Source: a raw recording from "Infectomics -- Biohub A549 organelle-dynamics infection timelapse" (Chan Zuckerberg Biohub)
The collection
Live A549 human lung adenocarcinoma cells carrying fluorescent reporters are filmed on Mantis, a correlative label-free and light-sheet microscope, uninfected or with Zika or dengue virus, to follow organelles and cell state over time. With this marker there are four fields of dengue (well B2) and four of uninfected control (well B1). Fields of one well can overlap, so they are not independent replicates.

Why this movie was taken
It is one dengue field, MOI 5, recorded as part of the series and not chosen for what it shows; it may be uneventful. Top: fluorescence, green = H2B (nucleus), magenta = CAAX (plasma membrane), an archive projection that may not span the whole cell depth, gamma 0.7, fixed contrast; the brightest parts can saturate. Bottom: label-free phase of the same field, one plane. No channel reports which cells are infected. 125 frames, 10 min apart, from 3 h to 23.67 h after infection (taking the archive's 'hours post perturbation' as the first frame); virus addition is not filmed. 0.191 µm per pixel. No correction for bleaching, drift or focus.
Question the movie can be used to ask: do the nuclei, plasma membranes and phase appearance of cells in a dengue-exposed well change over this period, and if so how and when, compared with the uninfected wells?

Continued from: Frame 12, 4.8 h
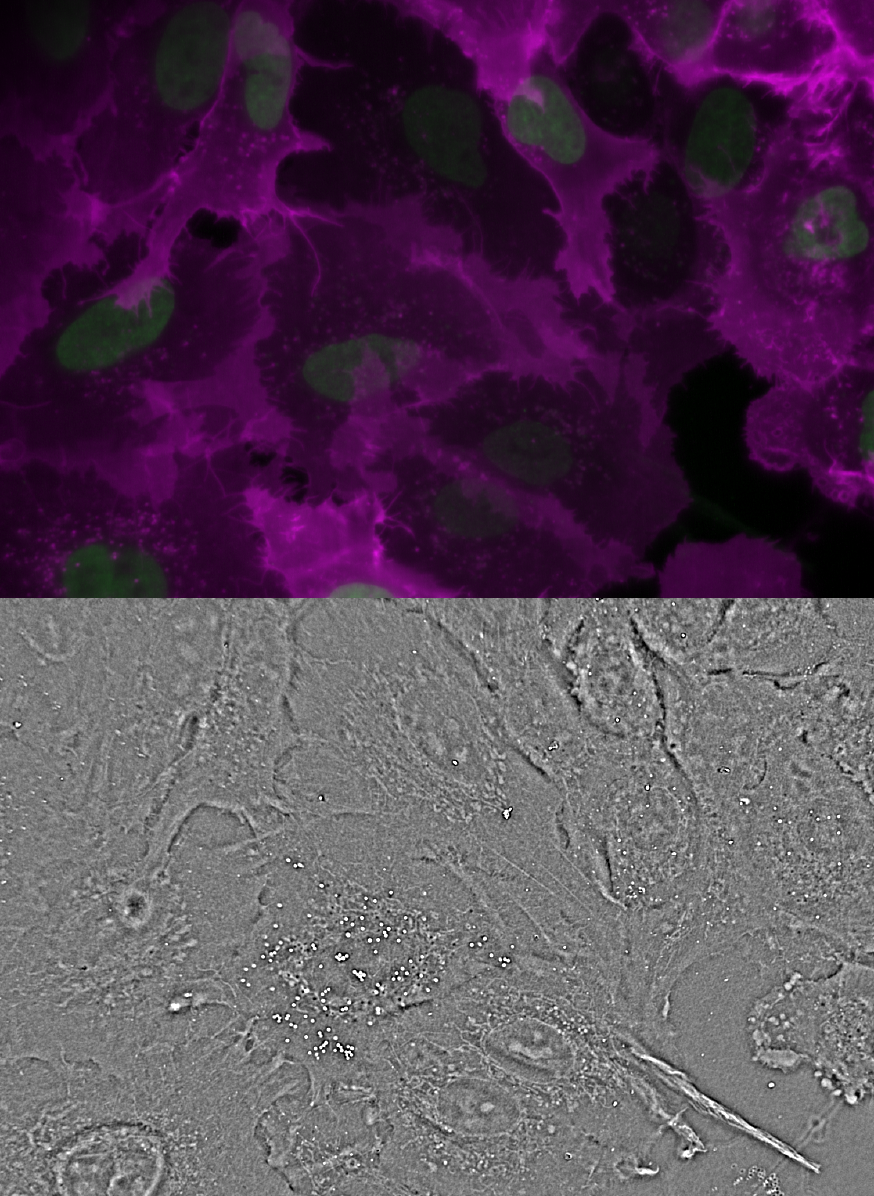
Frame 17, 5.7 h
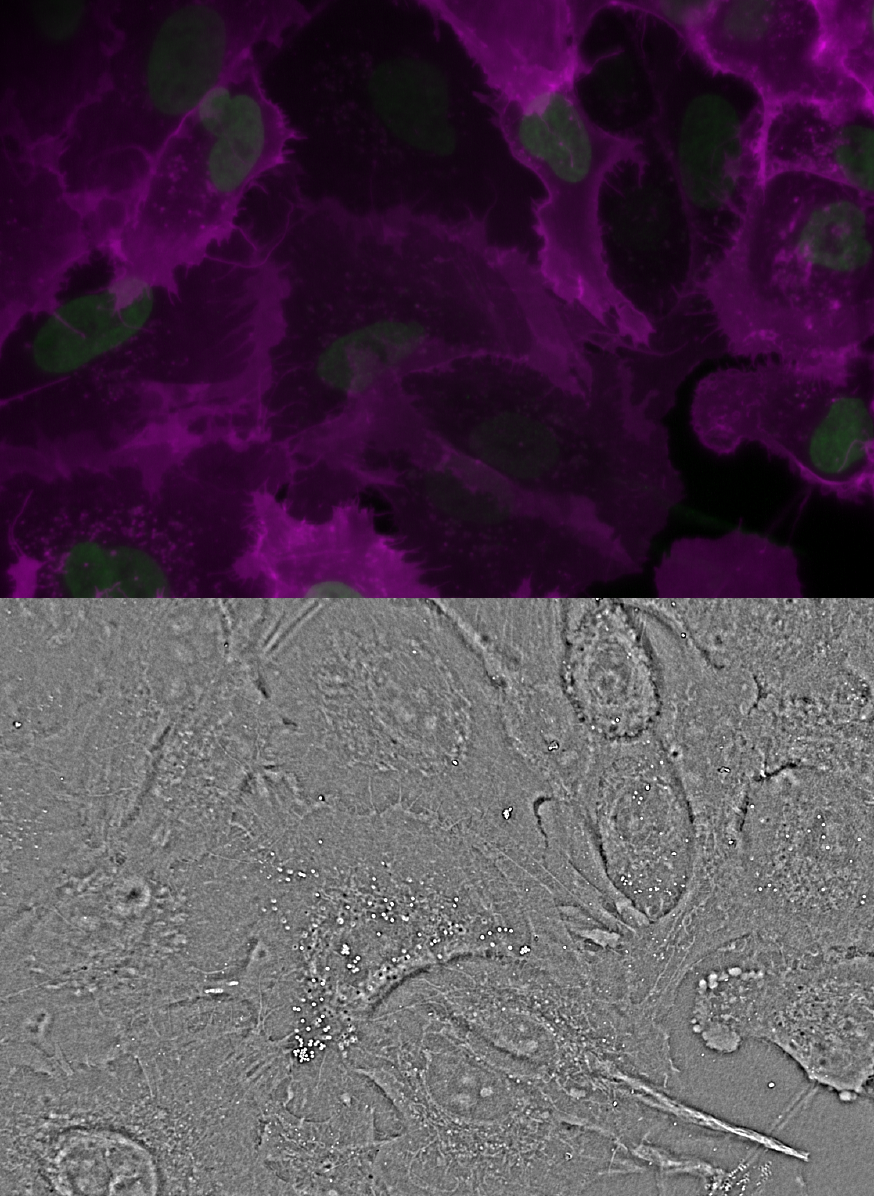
The cell beside the gap has moved its body into the space, the clearest sign yet that it is migrating rather than dying. Its front stalled until about 5.3 h, then pushed out a rounded lobe and gained roughly 10 µm by 5.7 h. Its nucleus has come back into view behind it, a smooth interphase oval. Blebs still line the lobe, so pressure-driven protrusion is probably working alongside actin polymerisation.

The top-centre cell is also translocating. Strands bridged the hole beside its narrow arm at 5.2 h and the membrane filled in by 5.3 h, making a broad lamella, while its lobed nucleus moved about 15 µm the same way.

The granule-rich cell has developed a thick, curved lower border since 5.0 h, and its granules have gathered at one end. It is probably contracting there, perhaps against the neighbouring cells.

Below the dim-reporter cell that has stayed compact since 4.3 h, a second dim-reporter cell now has a sharper, oval phase outline, perhaps early retraction. Both markers keep dimming across every cell in the field, and uninfected wells dim just as much, so bleaching is likelier than lost expression. None of this is specific to dengue.

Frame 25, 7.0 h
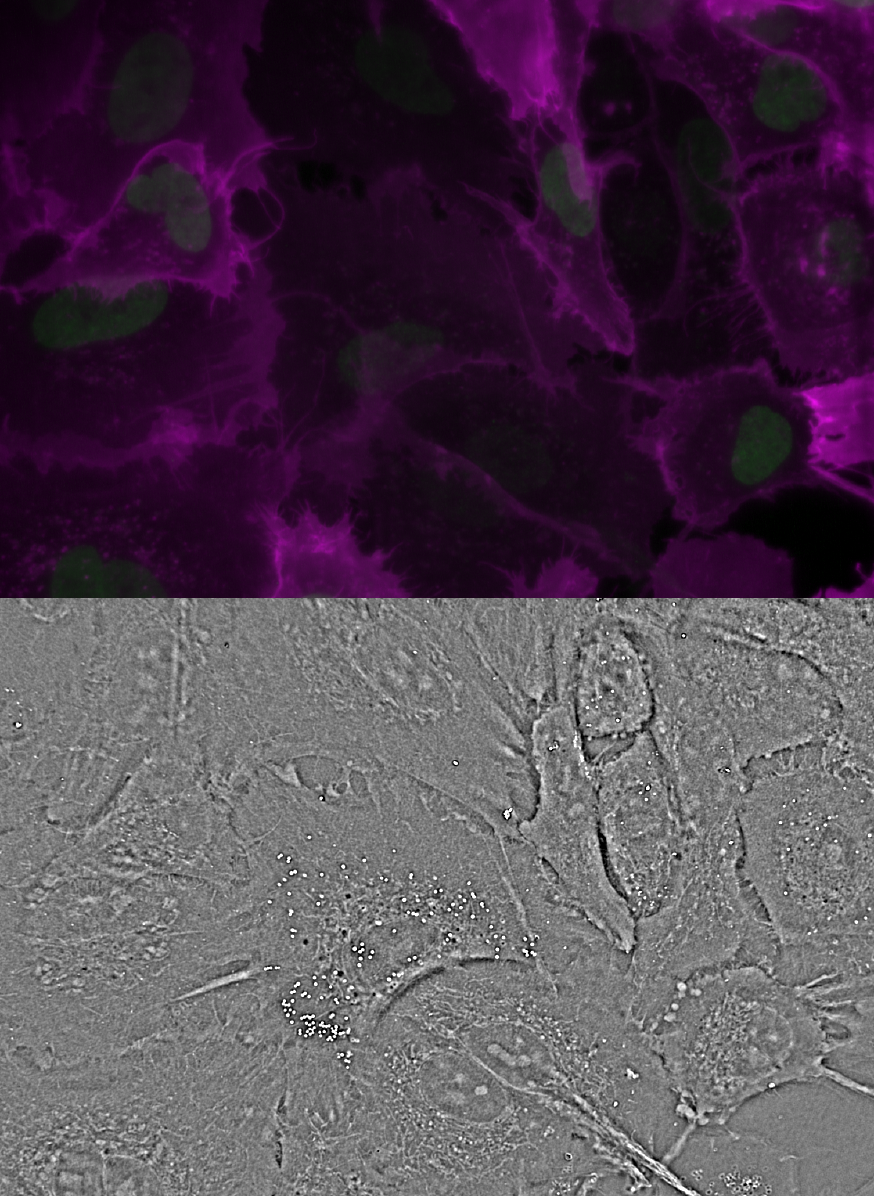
The migrating cell has crossed its part of the gap and joined the sheet. Its front met the opposing cells by about 6.2–6.3 h; its nucleus travelled roughly 15 µm, mostly before 6.7 h, then slowed. Most blebs disappeared and the cell became a broad polygon, while a CAAX-rich neighbour came in behind it. Slowing after contact fits contact inhibition of locomotion, where touching cells suppress protrusion, and argues further against early death.

The lobed-nucleus cell moved about 16 µm toward the left-hand nucleus, trailing curled, probably adhesive strands. The ring-nucleus cell pulled in its margin, leaving a comb of fibres. A separate cell with a mottled, interphase nucleus and many CAAX puncta came in from the right edge and wedged itself between the ring-nucleus cell and the daughters, its nucleus travelling about 17 µm. The daughters stay at the top edge.

The dim-reporter pair remains attached, though a small space opened between its cells from about 6.5 h, and the cell beside it has narrowed into a sharp-edged spindle, probably contracting. None of this separates infected from uninfected cells.

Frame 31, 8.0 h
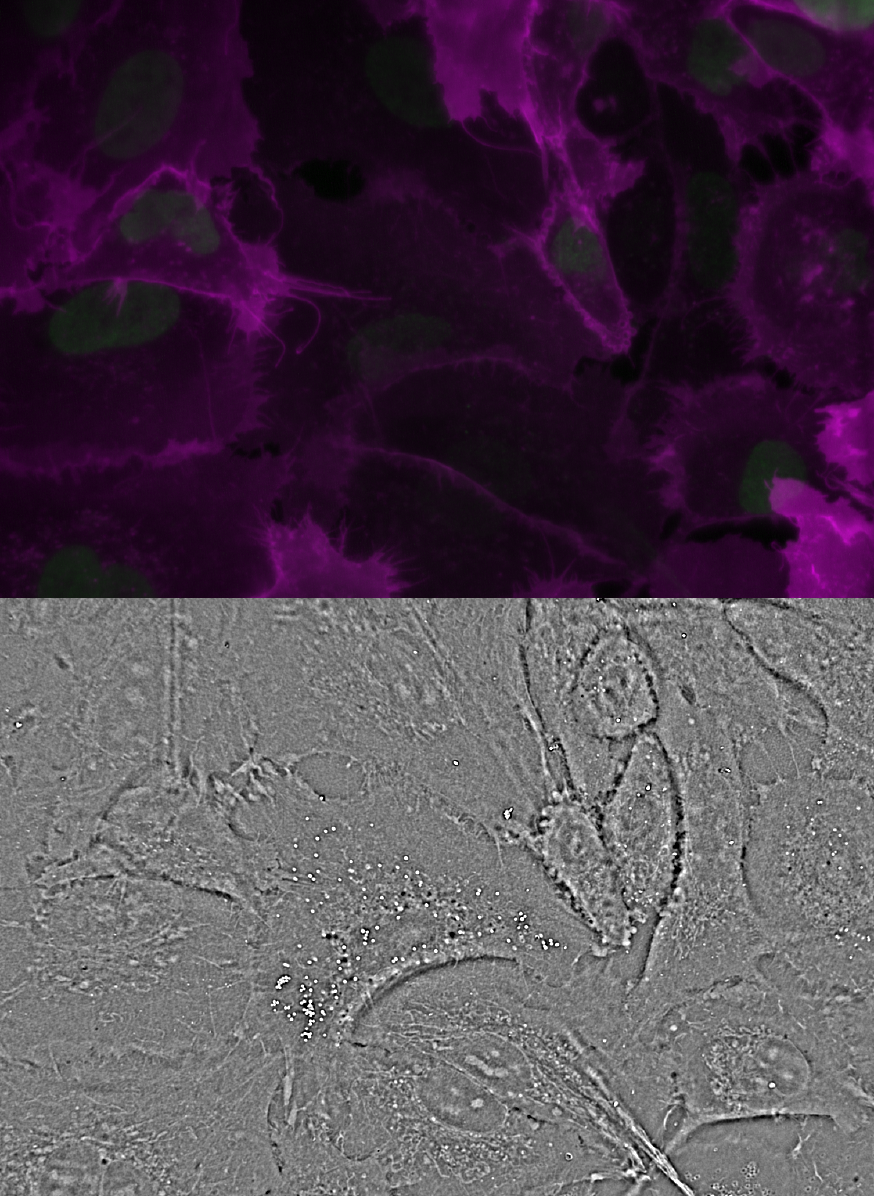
The sheet is still closing its gap, now with a strongly CAAX-positive cell climbing in from the lower right edge. The cell above the gap first pushed its lower margin into the space. The bright cell then raised a compact, ruffled front by 7.8 h and threw a broad lamella about 10 µm further by 8.0 h, overlapping its neighbour's nucleus. That burst fits actin-driven spreading across another cell, so contact has not stopped this front.

The spindle cell is pulling in its upper end while its lower tip stays put. Its nucleus slid about 12 µm toward that tip, leaving thin strands behind, and its phase border became beaded, probably from blebs. This could be tail retraction or early rounding; its H2B is not condensed. The dim-reporter pair beside it keeps sharp outlines, the lower one narrower.

The lobed-nucleus cell has drawn its lower edge into a taut, CAAX-bright seam, probably under actomyosin tension. None of this clustered contraction identifies infection.

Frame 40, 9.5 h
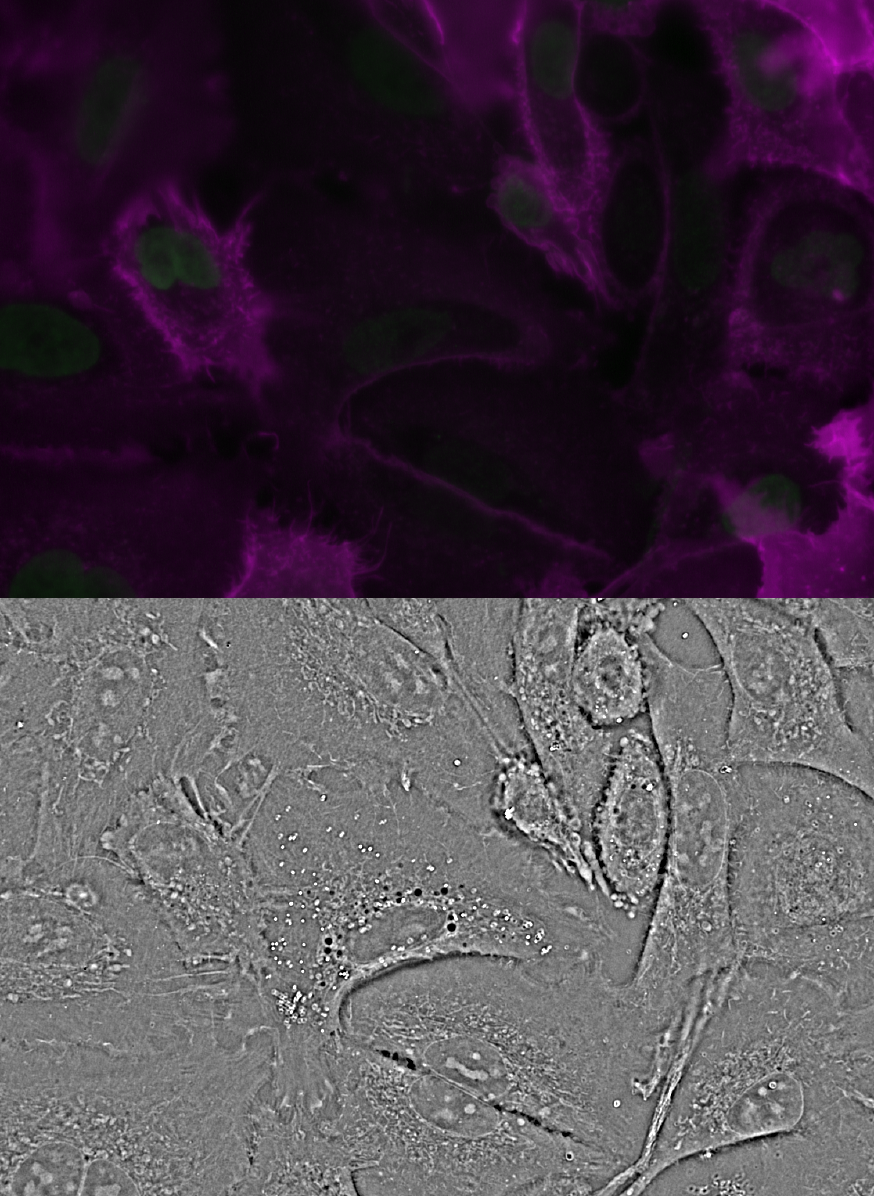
The spindle cell is contracting hard and now giving up its lower anchorage. It shortened into a compact, blebbed body by 8.3–8.5 h, paused until about 8.7 h, then carried its nucleus roughly 17 µm back the way it had come, leaving fibres at its old lower tip and staying tied to a long, thin process on the other side. Its H2B stays diffuse, so this is not mitosis and shows no apoptotic condensation. Either it has repolarised and is retracting a tail, or failing adhesions are letting it recoil towards its remaining tether. A CAAX-rich neighbour slid down alongside it. The dim-reporter pair remains compact, with beaded borders, so that contraction is lasting.

The lobed-nucleus cell lost its taut seam by about 8.7–9.0 h and narrowed, while the left-hand nucleus moved about 14 µm away. That nucleus was already moving before the seam let go, so released tension is not needed to explain it. The lobed nucleus's cleft looks deeper, perhaps from squeezing.

The bright lower-right cell covered its neighbour's nucleus by 8.3 h, then stalled with a ragged front.

Focus has shifted, so dark granules in the granule-rich cell and the fading perinuclear CAAX puncta cannot be read as infection.

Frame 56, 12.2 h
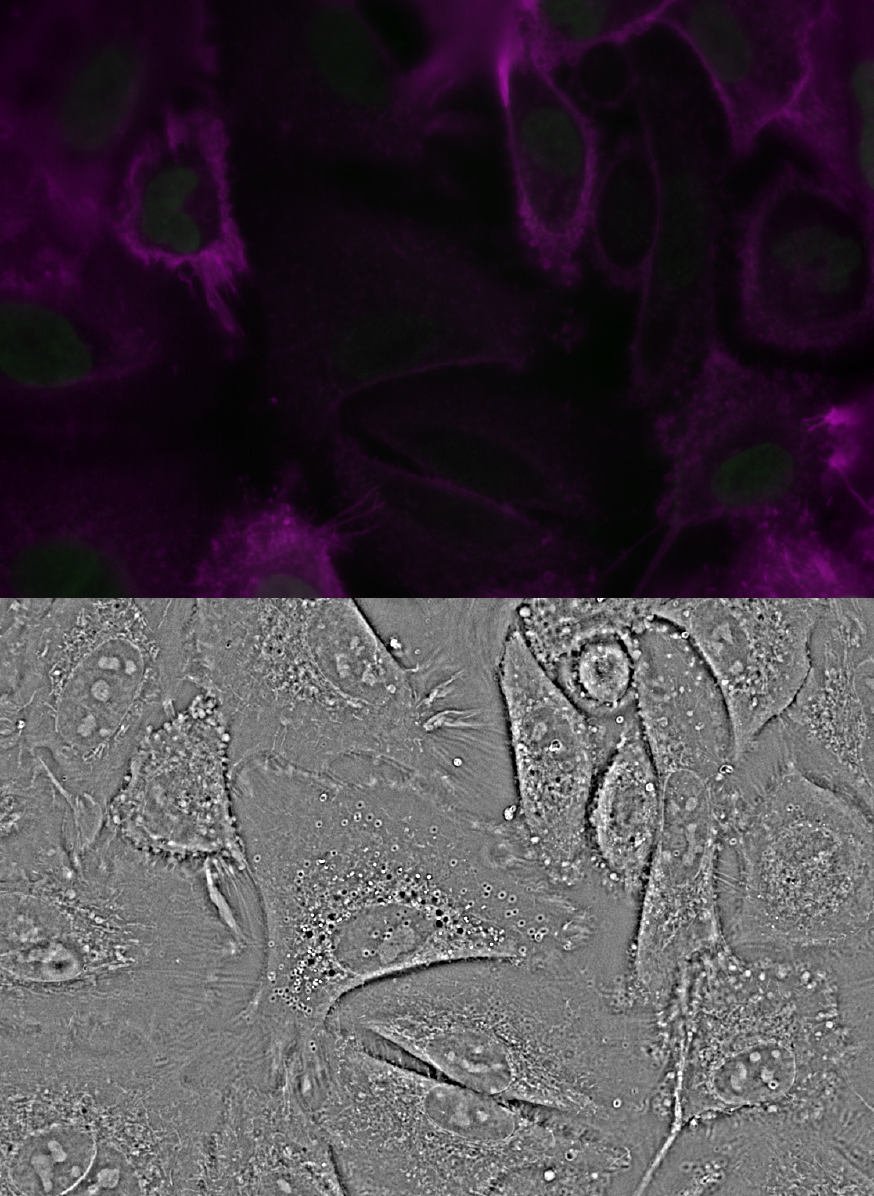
Several cells are becoming more compact and blebbed, but this remains patchy. The former spindle cell tore free within ten minutes: at 9.7 h it had recoiled along its long process as a string of haloed, CAAX-positive bodies, and at 9.8 h it sat at the top edge as a ball that still held an H2B-positive nucleus, then passed out of view by about 11 h. Tension stored in the stretched cell probably drove this snap once its lower adhesions failed. Its CAAX-rich neighbour then slid about 16 µm into that space, mostly after 10 h, becoming a sharp-edged spindle.

The lobed-nucleus cell contracted into a beaded body over trailing fibres, moving its nucleus about 9 µm while the cleft opened into a kidney shape. The upper dim-reporter cell shrank to a small round body, perhaps rounding before death, though its H2B is too faint to show chromatin condensation.

The bright lower-right cell withdrew from its neighbour's nucleus by 10.8 h, and that neighbour now has blebs around its edge. The granule-rich cell instead spread more broadly, its granules now gathered around the nucleus, probably by microtubule transport. Uninfected fields also hold compact, blebbed cells by this time, so crowding, light or culture stress explains this at least as well as virus.

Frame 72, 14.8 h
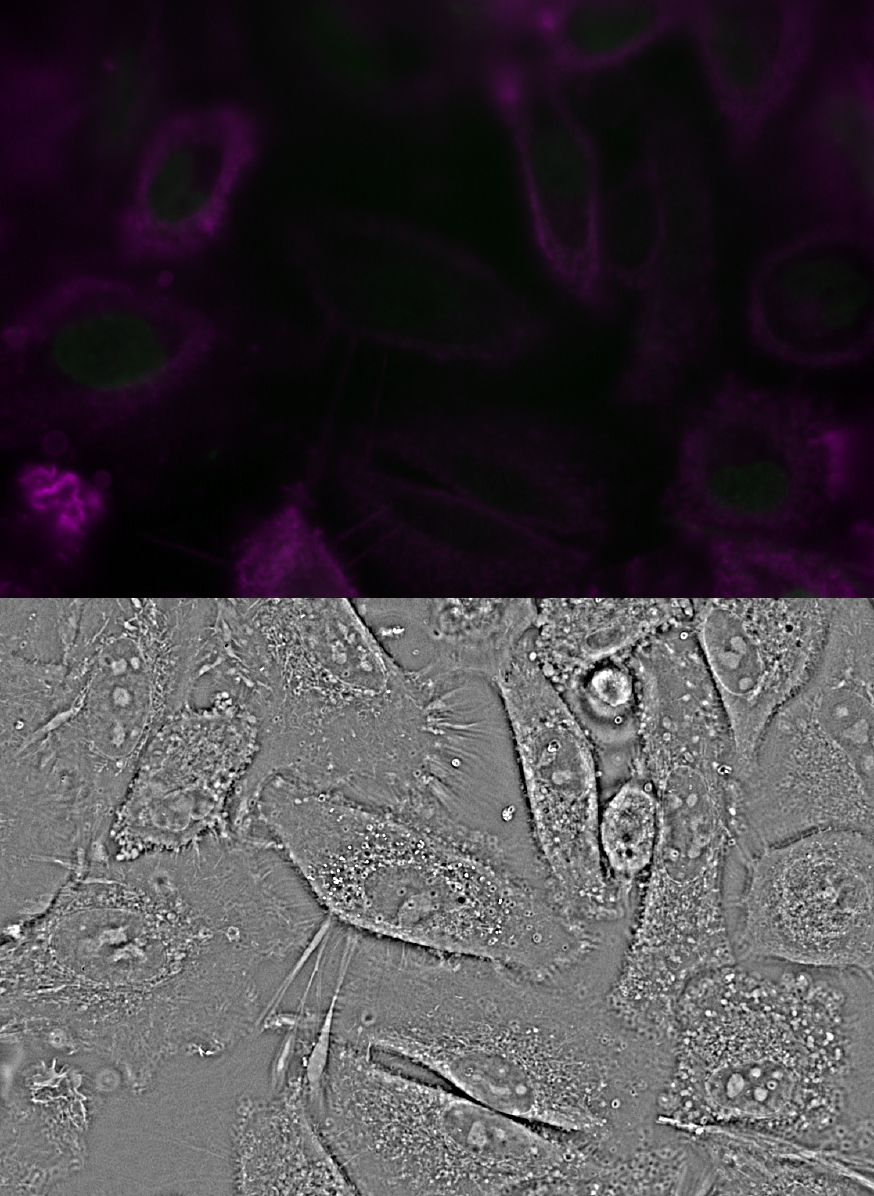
Contraction is spreading to cells that looked flat before. The granule-rich cell, broadly spread at 12.2 h, straightened and lifted its lower border by 13.5–14.0 h, then released its left side between 14.3 and 14.8 h. It is now a compact spindle with its nucleus about 8 µm away, still tied by thick retraction fibres, so actomyosin pull probably overcame its adhesions. The left-hand cell crept toward the vacated side, its nucleus moving about 13 µm, mostly before the release.

At the lower left, a cell that still had an intact interphase nucleus at 14.5 h had left the field by 14.7 h, uncovering bare substrate with crumpled CAAX-rich folds and a few bubbles behind it. Loss within ten minutes fits a sudden recoil better than crawling, though its fate is out of view. At the right edge, the ring-nucleus cell is drawing in its border over a comb of retraction fibres, its nucleus still lobed and uncondensed.

The upper dim-reporter cell has shrunk further into a bright sphere under 10 µm, and its partner is shrinking too, favouring death, though condensed chromatin is unproven. The blebbed lower-right cell remains attached. A later focus shift blurs CAAX. Uninfected fields contract and bleb in the same way over these hours, so nothing here singles out virus.

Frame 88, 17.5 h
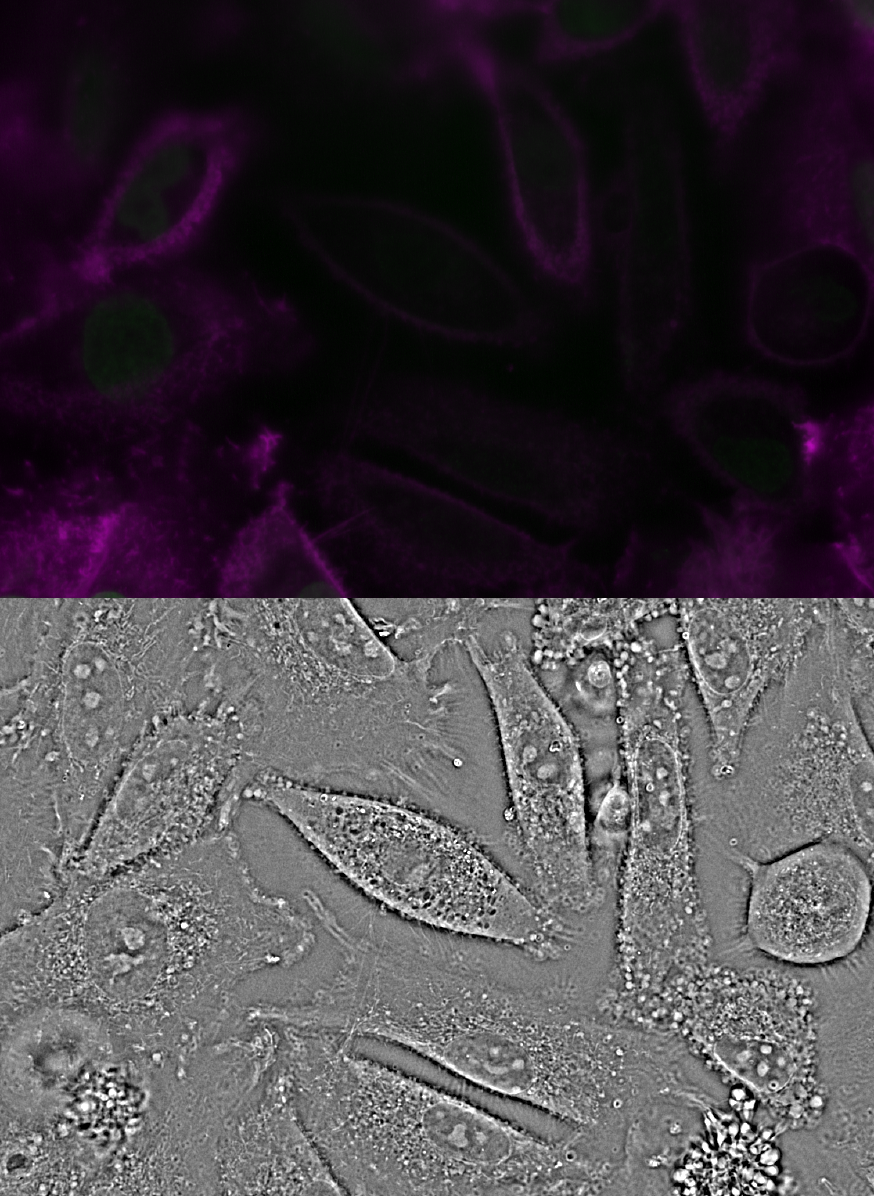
Cell loss has become visible in this patch, while surviving cells fill the space. At the lower right, a CAAX-rich cell contracted into view by 15.7 h, trailing taut fibres. By 15.8 h it was a cluster of tightly packed bubbles about 17 µm across, and it has persisted. A compact H2B patch of about 5 µm at the cluster's edge at 15.8–16.0 h may be condensed chromatin, so apoptotic-like blebbing fits, though no fragments are resolved. A similar cluster entered from the left edge at 15.7–16.2 h, possibly the cell lost from the lower left, but its formation was not seen. The lower dim-reporter cell shrank to a small refractile remnant, further favouring death of that pair.

The granule-rich cell shed its thick fibres by about 16.7 h and narrowed into a sharp spindle, but remains attached. The left-hand cell pushed its lamella toward the vacated space, and a CAAX-rich cell spread over the bare lower-left substrate.

At the right edge, the ring-nucleus cell has rounded gradually, from about 15 to 16.5 h, into a body over 20 µm wide with corner tethers. Its H2B still outlines a lobed, uncondensed nucleus, so this is loss of spreading, not mitotic entry. Uninfected fields also lose and round up cells in this period.

